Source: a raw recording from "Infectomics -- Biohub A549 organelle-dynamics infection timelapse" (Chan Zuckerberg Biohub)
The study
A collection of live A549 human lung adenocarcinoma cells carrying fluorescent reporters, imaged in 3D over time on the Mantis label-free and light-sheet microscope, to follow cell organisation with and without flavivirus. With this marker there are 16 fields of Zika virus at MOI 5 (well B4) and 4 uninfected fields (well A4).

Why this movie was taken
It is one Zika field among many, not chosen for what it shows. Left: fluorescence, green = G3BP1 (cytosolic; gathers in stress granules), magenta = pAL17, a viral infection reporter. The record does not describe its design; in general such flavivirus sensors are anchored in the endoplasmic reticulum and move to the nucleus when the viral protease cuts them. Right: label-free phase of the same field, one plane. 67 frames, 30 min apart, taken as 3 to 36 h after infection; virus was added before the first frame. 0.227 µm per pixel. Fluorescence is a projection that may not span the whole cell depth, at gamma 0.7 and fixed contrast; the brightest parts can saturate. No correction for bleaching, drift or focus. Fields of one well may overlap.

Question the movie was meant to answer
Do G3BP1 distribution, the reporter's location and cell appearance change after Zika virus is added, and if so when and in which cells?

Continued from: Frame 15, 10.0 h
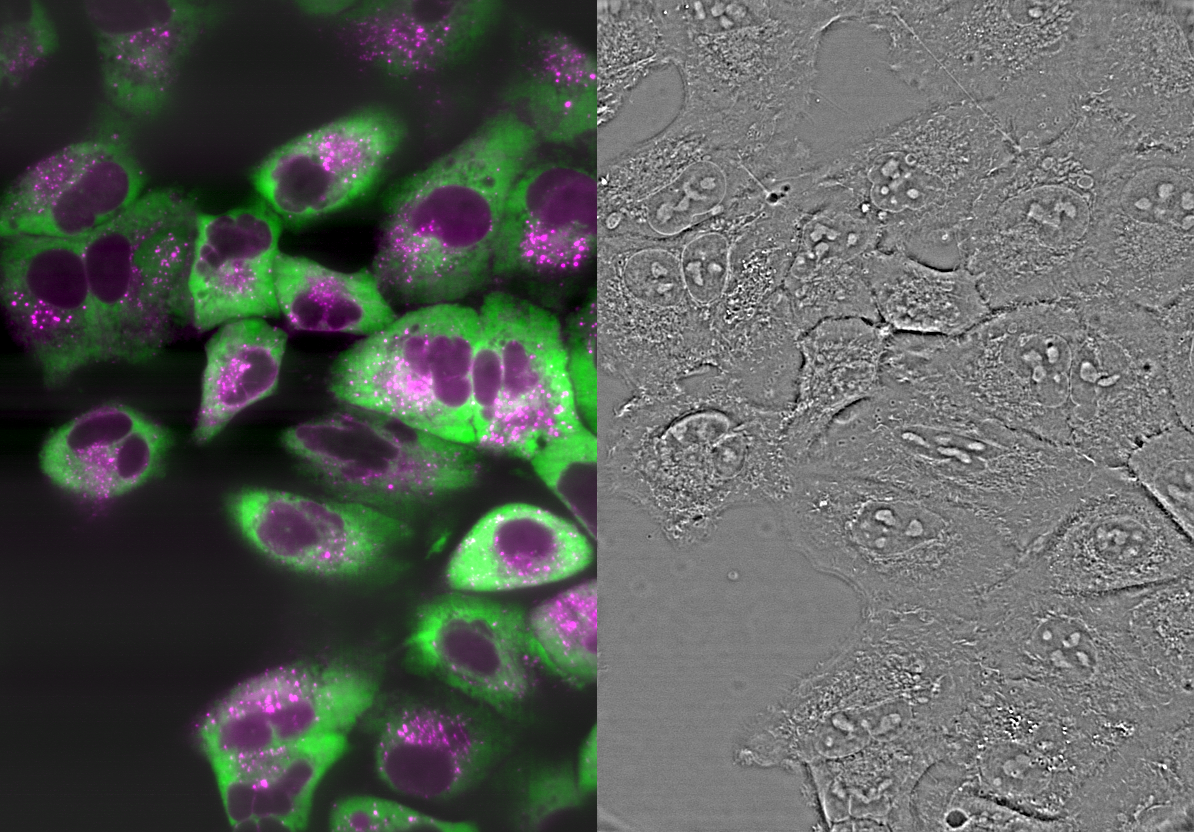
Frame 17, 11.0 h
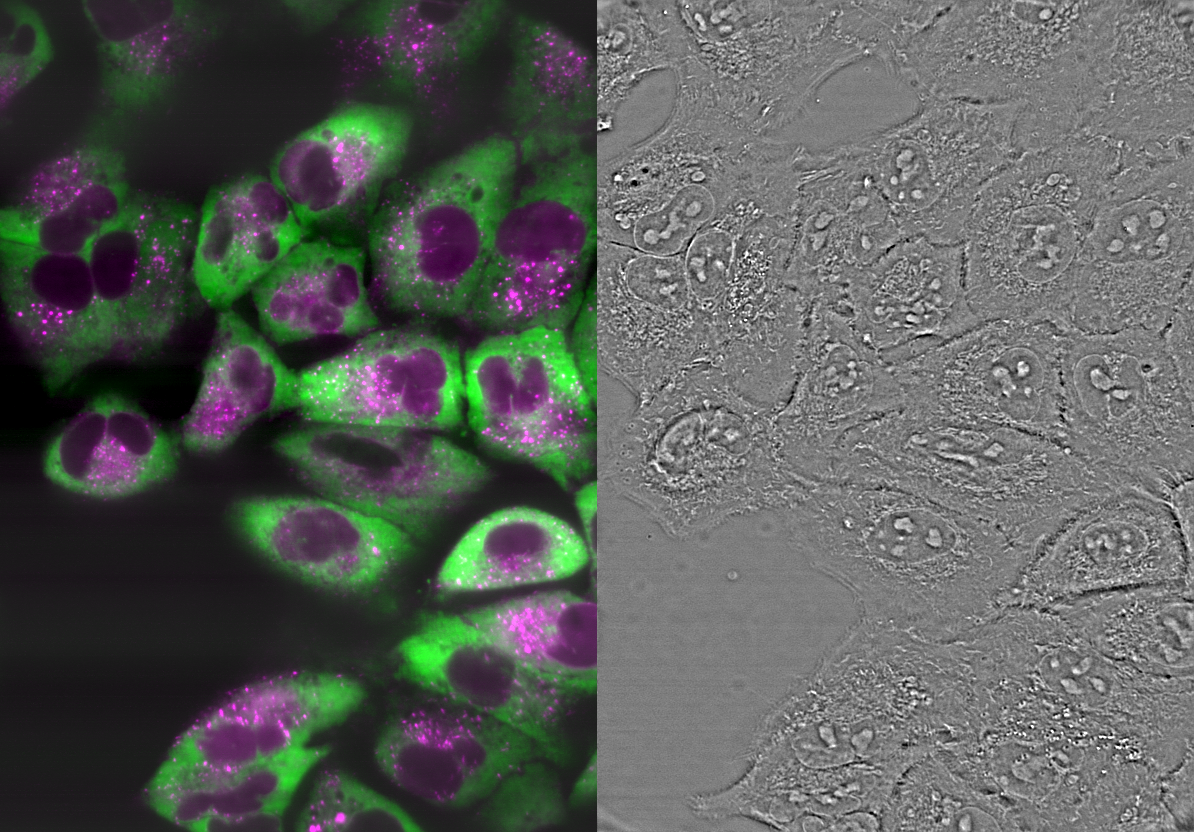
The A549 sheet consolidates after its two divisions, still with no convincing infection response. The second division's daughters keep spreading: the upper one broadens into the gap beneath the first pair, and the lower one reaches the bright central cell. The upper newborn nucleus goes from a few lobes to a cluster, while the lower stays more compact, so sister nuclei again diverge as they remodel after mitosis.

In the right-hand cell of the bright pair, nuclear bodies that looked separate at 10.5 h appear as a joined horseshoe by 11.0 h. This favours connected lobes over separate nuclei, with the link probably lying outside the imaged depth earlier. A dark seam opens between this cell and its partner, probably as they pull back from their shared border. At the lower free edge, a cell pushes a pointed protrusion over bare substrate.

Pale spots in the bright cells still probably reflect pAL17 puncta over diffuse G3BP1, so I would not call them stress granules. Nuclear pAL17 shows no clear rise, so protease activity remains undetected.

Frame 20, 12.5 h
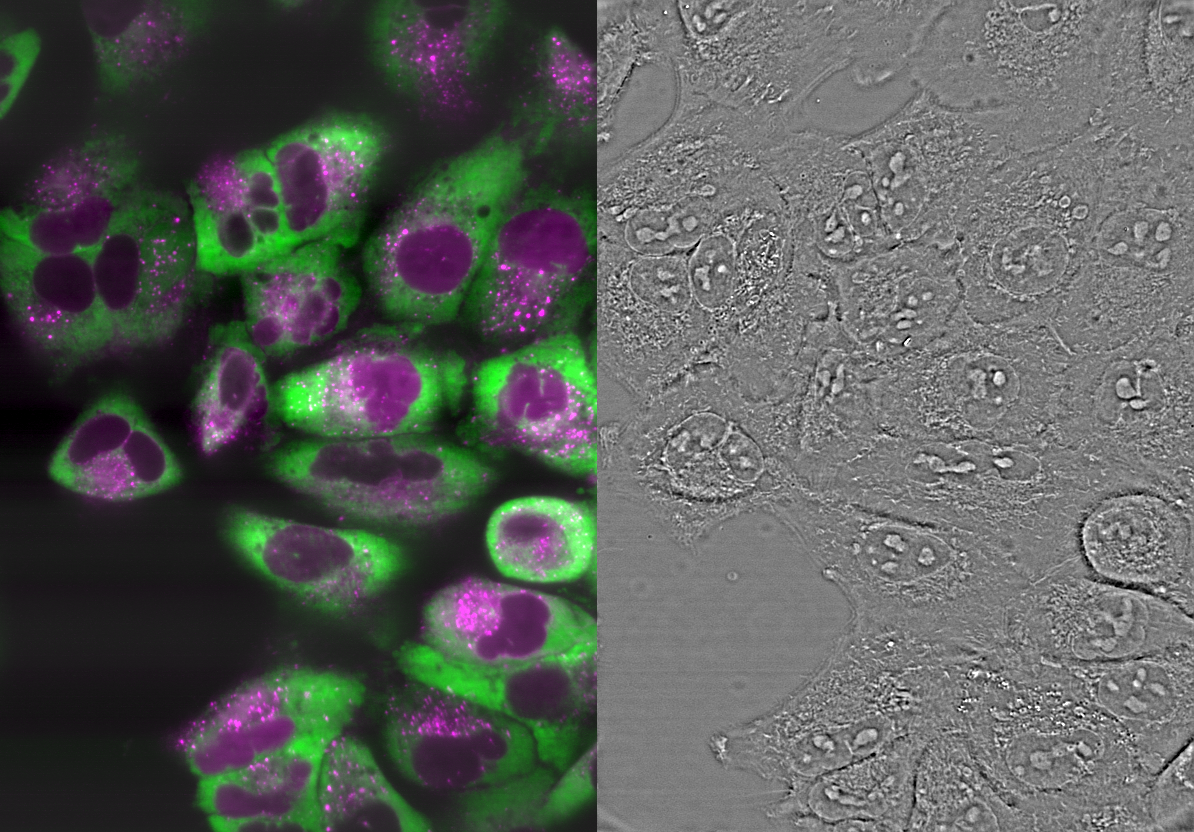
Nuclear pAL17 begins to rise in a few A549 cells, possibly the first sign of viral protease. In the bright pair and in the large smooth-nucleus cell near the right edge, the nuclear interior brightens by about half between 11.0 and 12.5 h, whereas the dark-nucleus pair stays flat and nuclei in uninfected fields do not rise at this age. Overlying puncta and compaction of the left partner's nucleus could contribute in the pair, but the large nucleus is smooth with its puncta to one side. In a similar ER-anchored sensor, dengue protease sends reporter to the nucleus from about 8 h (PMC9640912), so this timing is plausible, though one short interval cannot prove cleavage.

One strongly G3BP1-positive cell on the lower right abruptly rounds up, losing its pointed tail by 12.5 h. Its nucleus stays sharply bounded and excludes G3BP1, so contraction or partial detachment is likelier than mitosis.

The bright pair's right-hand nucleus narrows its horseshoe gap to a G3BP1-lined cleft, further supporting connected lobes. The lower daughter of the first division, by contrast, has a nucleus split into smaller bodies, with no mitosis seen since its birth. G3BP1 otherwise stays diffuse, without convincing stress granules.

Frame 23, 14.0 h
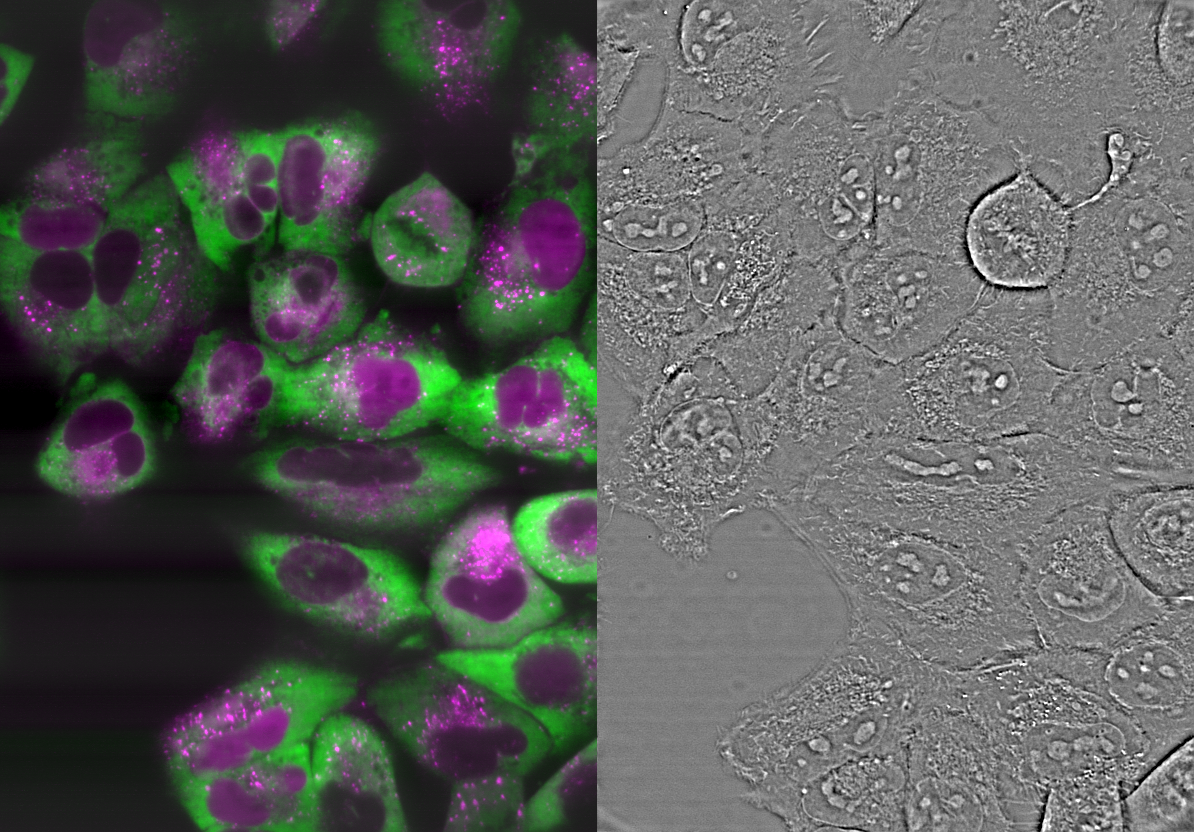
A third A549 cell, to the right of the first division's daughters, enters mitosis and reaches metaphase. Its smooth nucleus at 13.0 h gives way by 13.5 h to a ragged zone filled with pAL17 puncta, as its margin pulls into concave arcs. By 14.0 h it has rounded around a G3BP1-excluding chromosome plate, with puncta scattered on both sides and a knobbed cytoplasmic strand still tethering it. Its fairly strong nuclear pAL17 signal is lost as the envelope breaks down, which again supports a soluble nuclear pool.

The nuclear pAL17 rise continues in the large-nucleus cell, which gains about another third by 14.0 h without dividing, while the bright pair holds the level it reached by 12.5 h. The dark-nucleus pair shows no change. Gradual filling of some interphase nuclei but not of their neighbours fits asynchronous viral cleavage better than focus or mitotic reimport, though it is still early to be sure.

The rounded teardrop cell keeps a sharply bounded nucleus with visible nucleoli, as expected after contraction rather than mitosis. Its lower-left neighbour reorients, and its pAL17 puncta become a dense cap beside a nucleus that stays dim, probably by organelle clustering rather than cleavage. G3BP1 forms no convincing stress granules.

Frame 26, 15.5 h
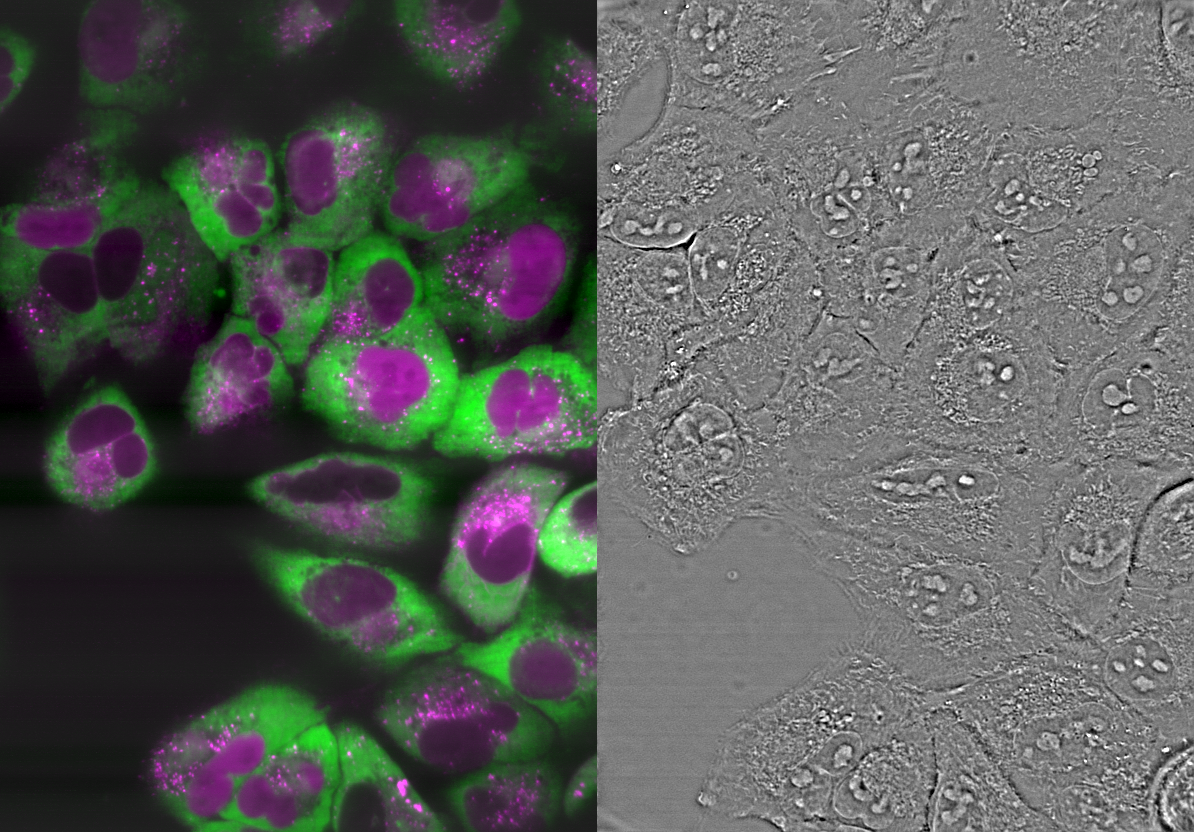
Nuclear pAL17 now climbs clearly in the bright pair, the strongest sign of viral protease so far. Both interphase nuclei gain nearly half again between 14.0 and 15.5 h and outshine their own cytoplasm, and the large-nucleus cell keeps filling. Around a third of nuclei here now exceed their cytoplasm by a wide margin, whereas nuclei in uninfected fields of this age stay darker than theirs. The dark-nucleus pair does not change, so infection, if this reports it, is proceeding at different speeds in neighbouring cells. The bright central cell brightens while changing from spindle to rounded outline, probably by retracting its pointed ends.

The third mitotic cell divides within the first half hour. By 14.5 h it has become two daughters with reformed, G3BP1-excluding nuclei and pAL17 puncta gathered beside them. The upper daughter spreads along the path of the old tethering strand, which probably guided it, and its nucleus becomes lobed by 15.5 h; the lower one wedges against the bright central cell and its nucleus turns oval. The upper nucleus regains about its mother's pAL17 level, so reimport of a soluble pool is enough to explain it.

The dense pAL17 cap loosens beside its dim nucleus, supporting reversible organelle clustering. G3BP1 remains diffuse, without convincing stress granules.

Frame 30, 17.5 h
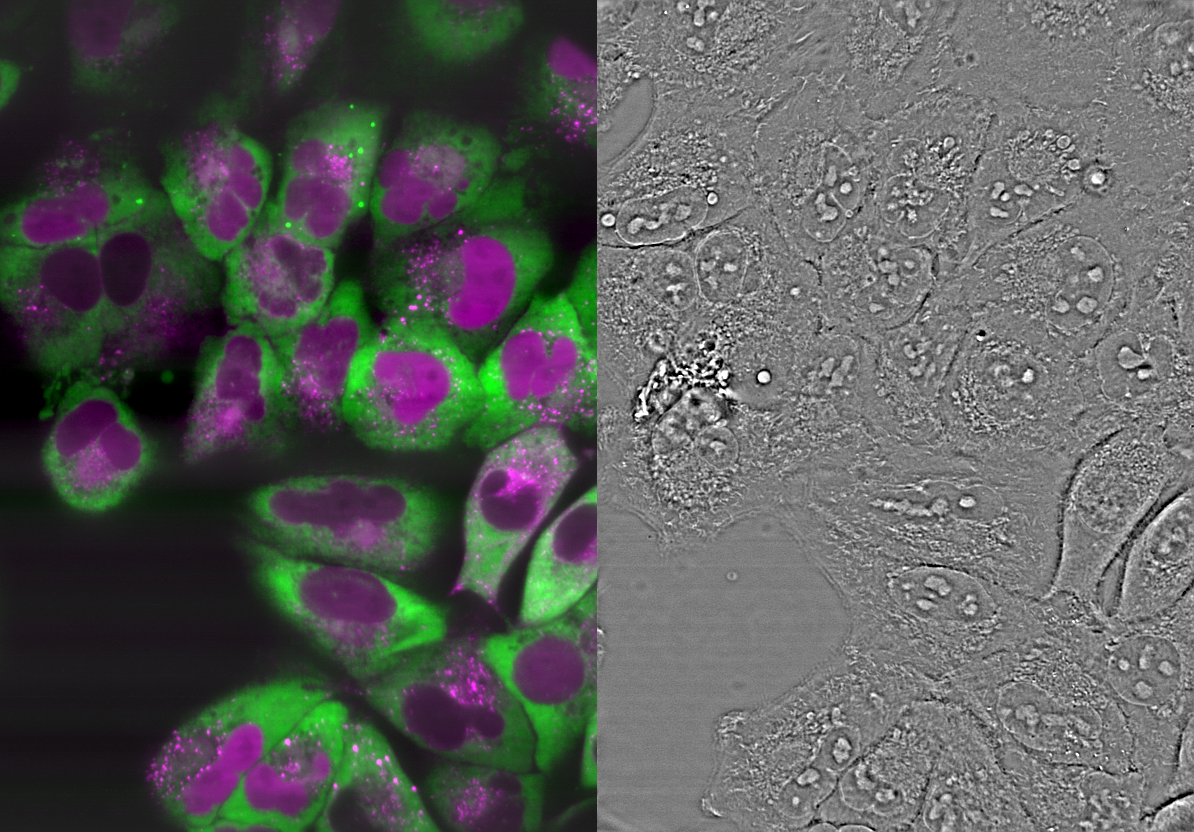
Nuclear pAL17 filling spreads to more A549 cells, consistent with advancing Zika protease activity. The large-nucleus cell and the bright pair stay high, and the daughters of the first and third divisions and the cell above the dark-nucleus pair brighten too, so by about 18 h roughly half the nuclei outshine their cytoplasm; in uninfected fields none do. The long-nucleus cell is just starting, and the dark-nucleus pair and the pAL17-rich cell still hold back.

In the third division's upper daughter and a lower free-edge cell, a rounded, hazy pAL17 patch with little G3BP1 collects in the nucleus's concave side. In other work Zika gathers ER into one compact viroplasm that bends the nucleus into a bean shape, in 23% of cells at 12 h and 79% at 24 h (PMC8699624). These patches are probably the same, although uninfected cells also keep some perinuclear pAL17.

The first G3BP1 puncta worth calling stress-granule candidates appear by 16.0 h in the first division's upper daughter, ringing its nucleus without matching pAL17 puncta. Fewer remain from 16.5 h, mainly at the margin, and diffuse G3BP1 is not clearly depleted.

Refractile granules and loose G3BP1 fragments gather between the dark-nucleus pair and the binucleate cell, probably remains of a damaged cell whose death I did not see. The pAL17-rich cell draws in sharply by 17.5 h, leaving tethering strands.

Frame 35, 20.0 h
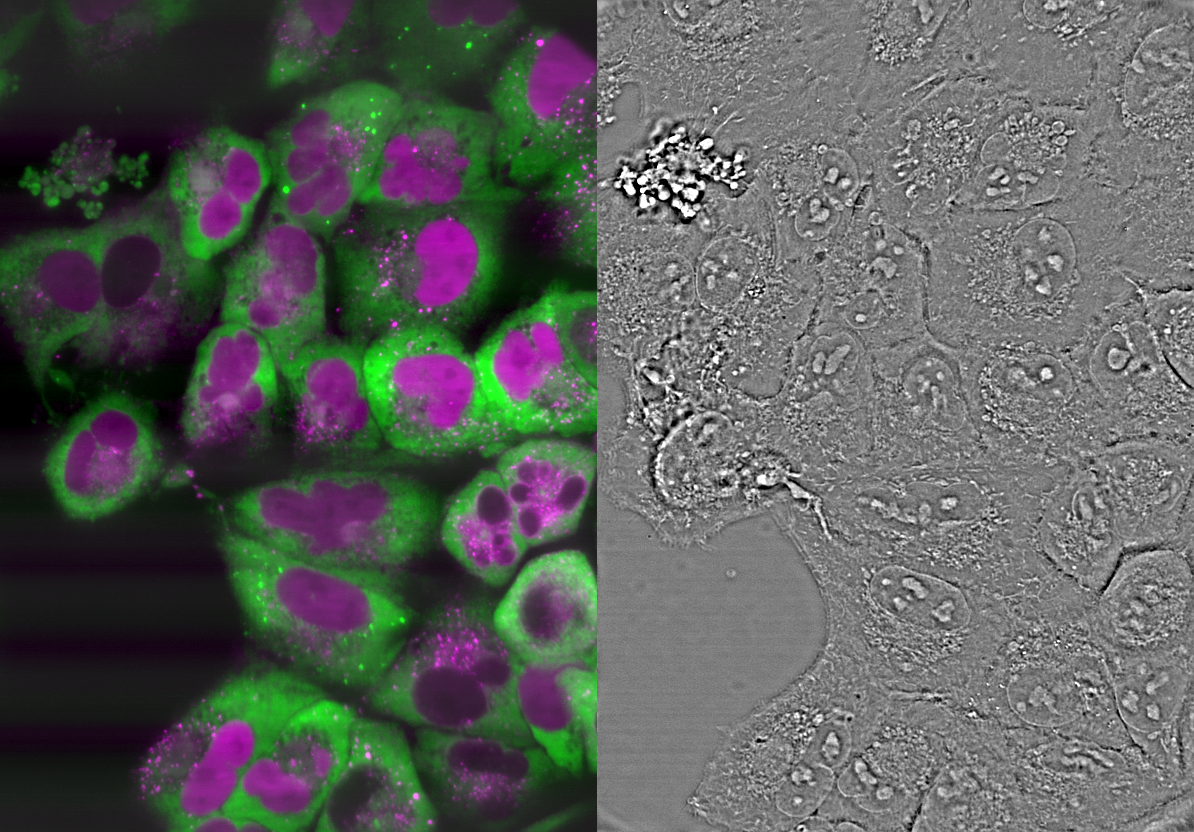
Nuclear pAL17 keeps filling in many A549 cells while others divide or die. From 17.5 to 20.0 h the large nucleus gains about another quarter, and the long-nucleus cell and the spindle cell beside the free edge brighten by roughly half. In uninfected fields nuclei stay dark, so asynchronous Zika protease activity is now the best explanation.

The pAL17-rich cell divides: it rounds around a G3BP1-excluding chromosome plate at 18.0 h, becomes two small daughters by 18.5 h, and these respread by 19.5 h. Its sharp contraction at 17.5 h was therefore probably early mitotic rounding. Each daughter now holds several dark, rounded nuclear bodies, either connected lobes or micronuclei from uneven segregation. They stay dark despite abundant cytoplasmic pAL17, so I see no evidence of cleavage there.

The cell above the dark-nucleus pair dies abruptly. Its nucleus is intact at 19.5 h, but by 20.0 h it is a cluster of refractile, G3BP1-containing blebs, which suggests apoptosis. Its nuclear pAL17 had doubled between 13 and 16.5 h, so Zika is a plausible cause, though uninfected cells also die occasionally.

G3BP1 puncta persist in the upper candidate cell, appear in a cell at the upper margin by 18.5 h, and arise in the spindle cell at 20.0 h, soon after its nucleus began to fill. Diffuse G3BP1 remains high.

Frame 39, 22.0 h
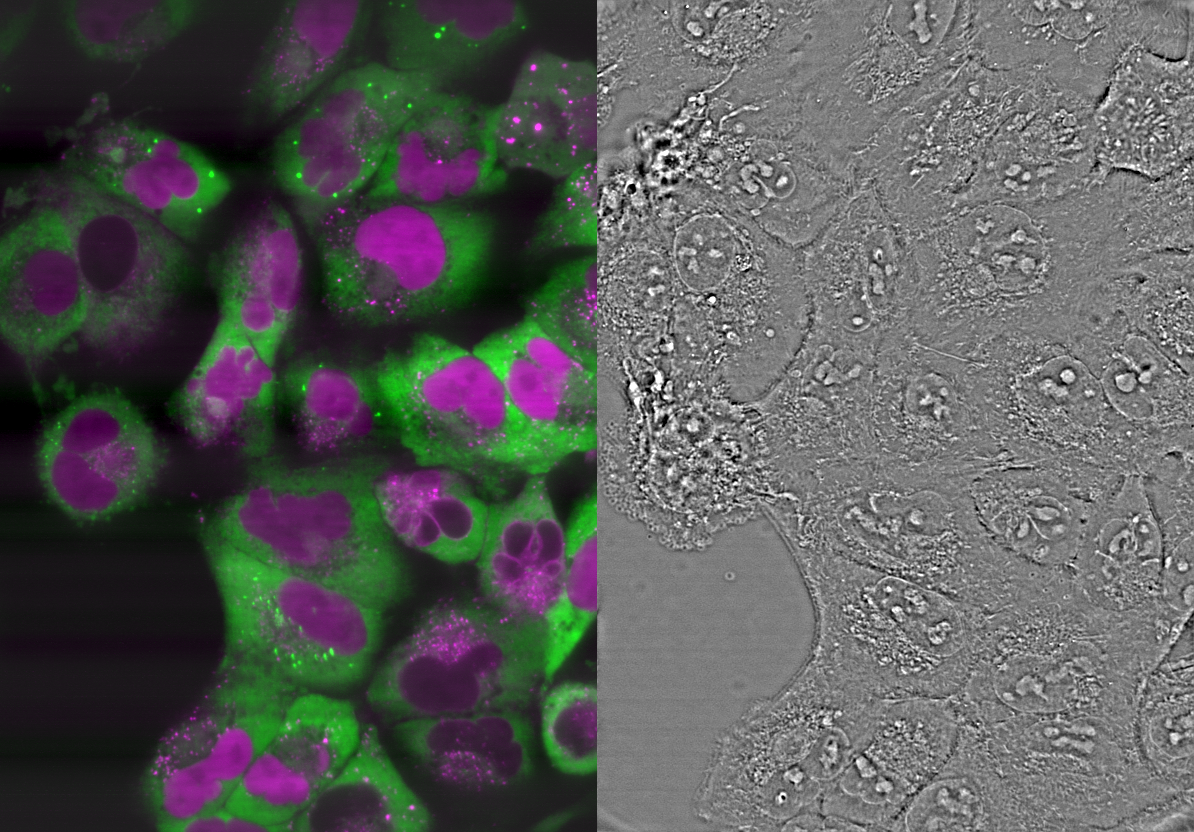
G3BP1 condensation continues in A549 cells whose nuclei have already filled with pAL17. Puncta in the spindle cell beside the free edge enlarge by 21.0 h, then cluster beneath its nucleus by 22.0 h; its nuclear pAL17 had doubled between 15 and 20 h. Puncta also persist in the upper candidate cell and appear in the cell next to the dead one, whose nucleus rose more than threefold by 19.0 h. Their persistence after the reporter turned on favours a response to infection, although most G3BP1 stays diffuse and not every filled cell forms puncta. In other work only about 10% of Zika-infected cells held stress granules at 24 h (PMC6613768).

In the left cell of the bright pair, a grey G3BP1-poor zone becomes visible beside the nucleus by 22.0 h, probably gathered viral and ER membrane.

The latest daughters' nuclei consolidate from many small bodies into a few larger ones by 22.0 h, favouring fusing or connected lobes over separate micronuclei. pAL17 lines their borders, consistent with reporter in nuclear-envelope or ER membrane, while their interiors stay dark.

The upper-right cell loses nuclear pAL17 by 21.0 h and its nuclear boundary by 21.5 h, leaving scattered puncta; this probably marks mitotic entry, although no plate is visible yet. The dead cell's remains disperse and lose G3BP1 signal, probably through membrane rupture.

